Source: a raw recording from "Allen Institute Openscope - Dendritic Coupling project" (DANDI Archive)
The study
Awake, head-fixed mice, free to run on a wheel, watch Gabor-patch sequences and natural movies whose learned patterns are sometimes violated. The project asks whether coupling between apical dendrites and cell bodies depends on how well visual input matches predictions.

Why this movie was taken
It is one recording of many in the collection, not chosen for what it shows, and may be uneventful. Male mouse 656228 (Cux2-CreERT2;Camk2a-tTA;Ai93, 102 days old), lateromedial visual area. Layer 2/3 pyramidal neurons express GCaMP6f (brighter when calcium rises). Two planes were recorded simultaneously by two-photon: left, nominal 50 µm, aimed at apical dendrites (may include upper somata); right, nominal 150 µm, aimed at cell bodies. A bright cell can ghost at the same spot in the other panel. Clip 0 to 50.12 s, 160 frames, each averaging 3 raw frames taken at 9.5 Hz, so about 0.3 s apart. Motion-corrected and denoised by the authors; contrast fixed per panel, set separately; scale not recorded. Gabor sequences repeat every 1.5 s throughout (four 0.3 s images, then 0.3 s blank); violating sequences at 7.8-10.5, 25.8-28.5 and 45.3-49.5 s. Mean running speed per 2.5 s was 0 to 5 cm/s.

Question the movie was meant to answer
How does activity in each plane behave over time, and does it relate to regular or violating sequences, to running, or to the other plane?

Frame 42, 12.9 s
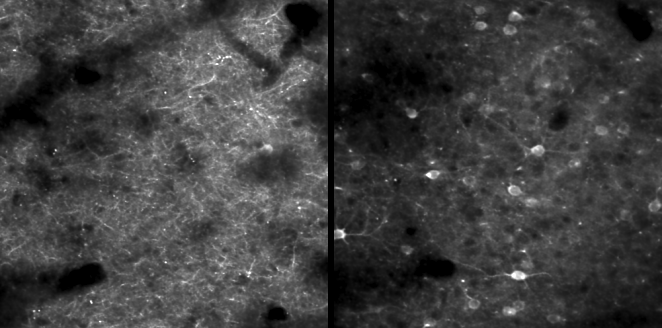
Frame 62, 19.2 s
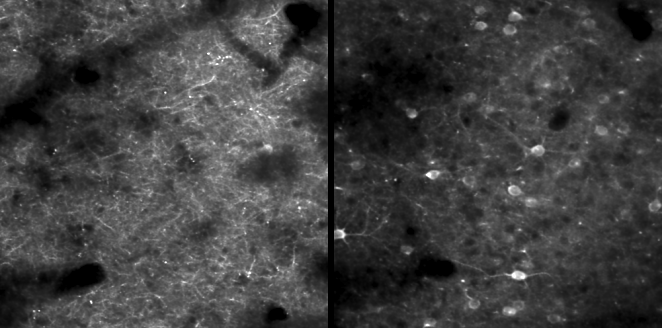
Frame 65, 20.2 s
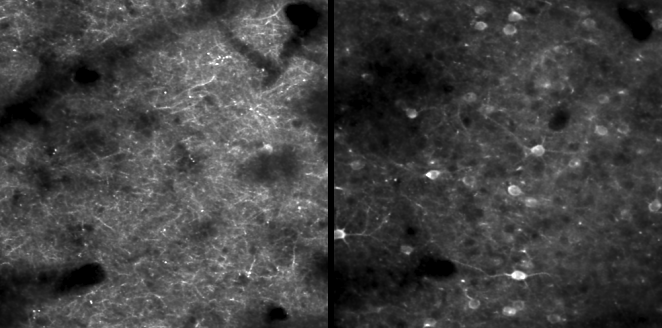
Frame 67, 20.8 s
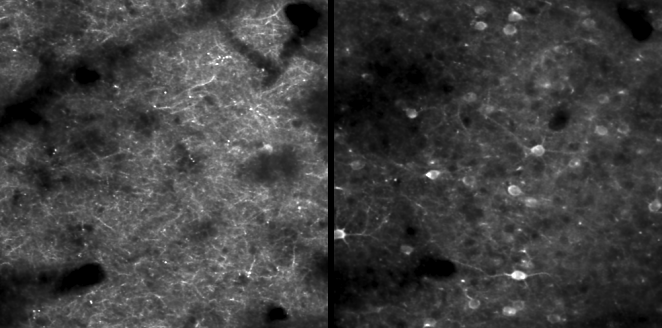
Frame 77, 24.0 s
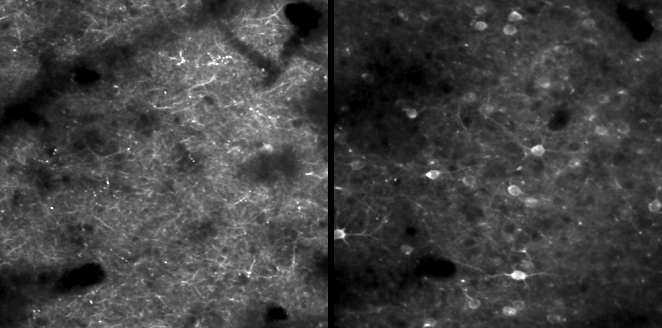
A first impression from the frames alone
A second deep soma shares that phase near sequence onset, offset from the field average. Peaks in the notes, strong and weak, lie near 11.0, 12.5, 13.9, 15.4, 19.9, 25.8, 30.6, 36.6, 37.8 to 38.1, 42.2 to 42.6 and 48.5 s. Nearly all fall 0 to 0.3 s after an inferred sequence onset. The contact sheets agree for several: almost absent at 47.9 s, clear at 48.5 s, and faintly visible at 41.0 s, another matching phase. The field average peaks about 0.6 s after onset, so this cell is earlier in the cycle or late from the previous one. Other somata do not share this: peaks near 25.2 to 25.5, 28.1, 30.9, 37.2 and 48.9 s fall about 0.6 to 1.2 s after onset. Different cells may therefore occupy different positions in the sequence, hidden by firing on only some repeats. The cell fires at this phase in both regular and violating periods.

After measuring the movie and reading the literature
A neuron fires only near sequence start
One nerve cell in a mouse's visual cortex ignores most repeats of a picture sequence, but all 12 of its detected flashes peak within about 0.3 seconds of a sequence starting, and what is probably the same cell does this again a week later.

Three tests the claim needs could not be run: the whole session, the actual Gabor orientations and positions, and the same soma during natural movies, where it is not visible.

What is seen is clear. A pyramidal cell near the lateral edge of the deeper plane, almost dark at rest, flashes about a dozen times in 50 s. All 12 detected peaks lie 0.03 to 0.31 s after a sequence onset, a window holding 21% of the frames, and a free search over periods returns 1.499 s. The result holds at four detection thresholds. Events placed at random times and passed through the same fit gave a vector strength of at most 0.73 in 150 runs, below the 0.83 to 0.98 found. One off-phase rise at 35.6 to 36.25 s counts against strict locking; it coincides with a bright dendritic event in the upper plane.

Chosen from some 300 regions, one cell is only borderline. The repeat matters more. A week later, registration puts it at (290, 201), and a region found independently at (289, 201) fires 12 of 12 times at onset phases of 0.14 to 0.27 s, or 12 of 13 at a looser threshold. Identity is probable, not proven. Locked strong regions number 10 of 31 and 13 of 36 in this mouse's two Gabor clips, against 3 of 34 in natural movies, where 1.7 are expected.

The cause is inferred. Correcting for averaging and calcium rise puts onset at 0.05 s and 0.19 s. In another mouse a cell at the same phase responds most to the first sequence after 9.8 s of blank, which favours a response to the first image. But that is one event in the one locked region of 25, and reading the time label as frame centre moves our cell's onset on the first day to 1.41 s, inside the blank. I give the first image 65% and a late response to the last image or blank 25%.

The cell follows 10 of 33 onsets, 2 of 7 surprise and 8 of 26 regular, with no relation to running. Orientation tuning would explain the skipping, since the predecessor project redraws orientation each sequence; untested here. Another soma shares the phase but fires on different repeats. That cells occupy different positions is hinted at here (two regions near 0.5 s) and clearer a week later, at 0.76 and 1.39 s.

PMC10192216 describes single-cell sequence responses under this design, and PMC10849505 cells preferring each element or the gray. Only the instance in LM, and its probable return a week later, is new.

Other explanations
1. Late response to D/U or to the blank (image offset at phase 1.2 s). About 25%. For: half-rise phases on uncorrected labels are mostly 1.3-1.46 s; frame-centre labelling gives 1.41 s; a cell group about 300 ms into gray is known in V1. Against: kernel fits of 0.05 and 0.19 s, and the first-sequence event in rec_15985228. Deciding test, not available: more sequences after long blanks, and raw-rate frames.
2. Anticipation of the next sequence. About 6%. For: ramping before sequence start is described in V1; onset on day 102 is very early. Against: day 109 onset is after the mark under either labelling (0.19 or 0.03 s).
3. Chance from picking one cell of many. About 2%. Against: the repeat at the matched position; locked strong ROIs 10 of 31 and 13 of 36 in this mouse's Gabor clips.
4. Technical rhythm (screen light, frame aliasing, motion), about 1%. Against: local to the soma with a flat surround; two same-phase cells light on different repeats.
5. Intrinsic 1.5 s rhythm, about 1%. Against: 1.499 s period and similar phase a week later.
6. Crosstalk does not explain the soma-shaped signal in the right panel. Left same-spot trace correlates 0.54; best distant left pixels 0.61-0.67 against a shift-null 95th percentile of 0.55. Bleed-through or the cell's own dendrite: undecided.

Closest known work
Nearest: PMC10192216 (opened, passages): predecessor OpenScope data, A-B-C-D-G Gabor sequences, layer 2/3 and 5 somata and dendrites, single-ROI sequence responses. Same: stimulus type and locked responses. Differs: primary visual cortex, ROIs chosen for reliability, Gabor positions resampled each day.
PMC10849505 (opened, passages): V1 layer 2/3, ABCD gratings then 800 ms gray; cells sorted by peak time, with A-, B-, C-, D- and gray-selective cells (A 6.1%, gray 9.4% on day 0) and a group about 300 ms into gray. Same: cells at different positions in a sequence. Differs: trial averages, long gray, cells not tracked over days.
PMC10860604 (opened, passages): responses to violations over days, by population mean and D-G/U-G selectivity.
PMC12094227 (abstract only): diverse image and omission responses.
LEFT AS NEW: only the instance, in LM: a cell near sequence start that skips most repeats and probably keeps its phase a week later.

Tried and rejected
Surprise effect: none seen (p 0.81, only 7 surprise sequences, little power). Running: none at 2.5 s resolution. Co-firing of the two same-phase somata: not above chance. Natural-movie control: the soma is not visible at its registered place; a nearby dendrite has 5 scattered events (p 0.81), so the control holds only for the field, where 3 of 34 strong ROIs pass p < 0.05 and one p < 0.01. Population step after the blank in rec_15985228: none clear, so clock calibration rests on one cell. ROI counts in a check include dendrites and noise, and neighbouring ROIs are not independent. One registration script failed, redone in a check.
PROCESSING. Authors' denoising and motion correction, 3-frame averaging, fixed contrast, gamma and shrinking blur or scale timing and brightness; averaging limits phase precision to about 0.1-0.15 s. They would not create a 1.5 s period in one soma. The excerpt is 50 s of a longer session, so stability within the session is unknown.

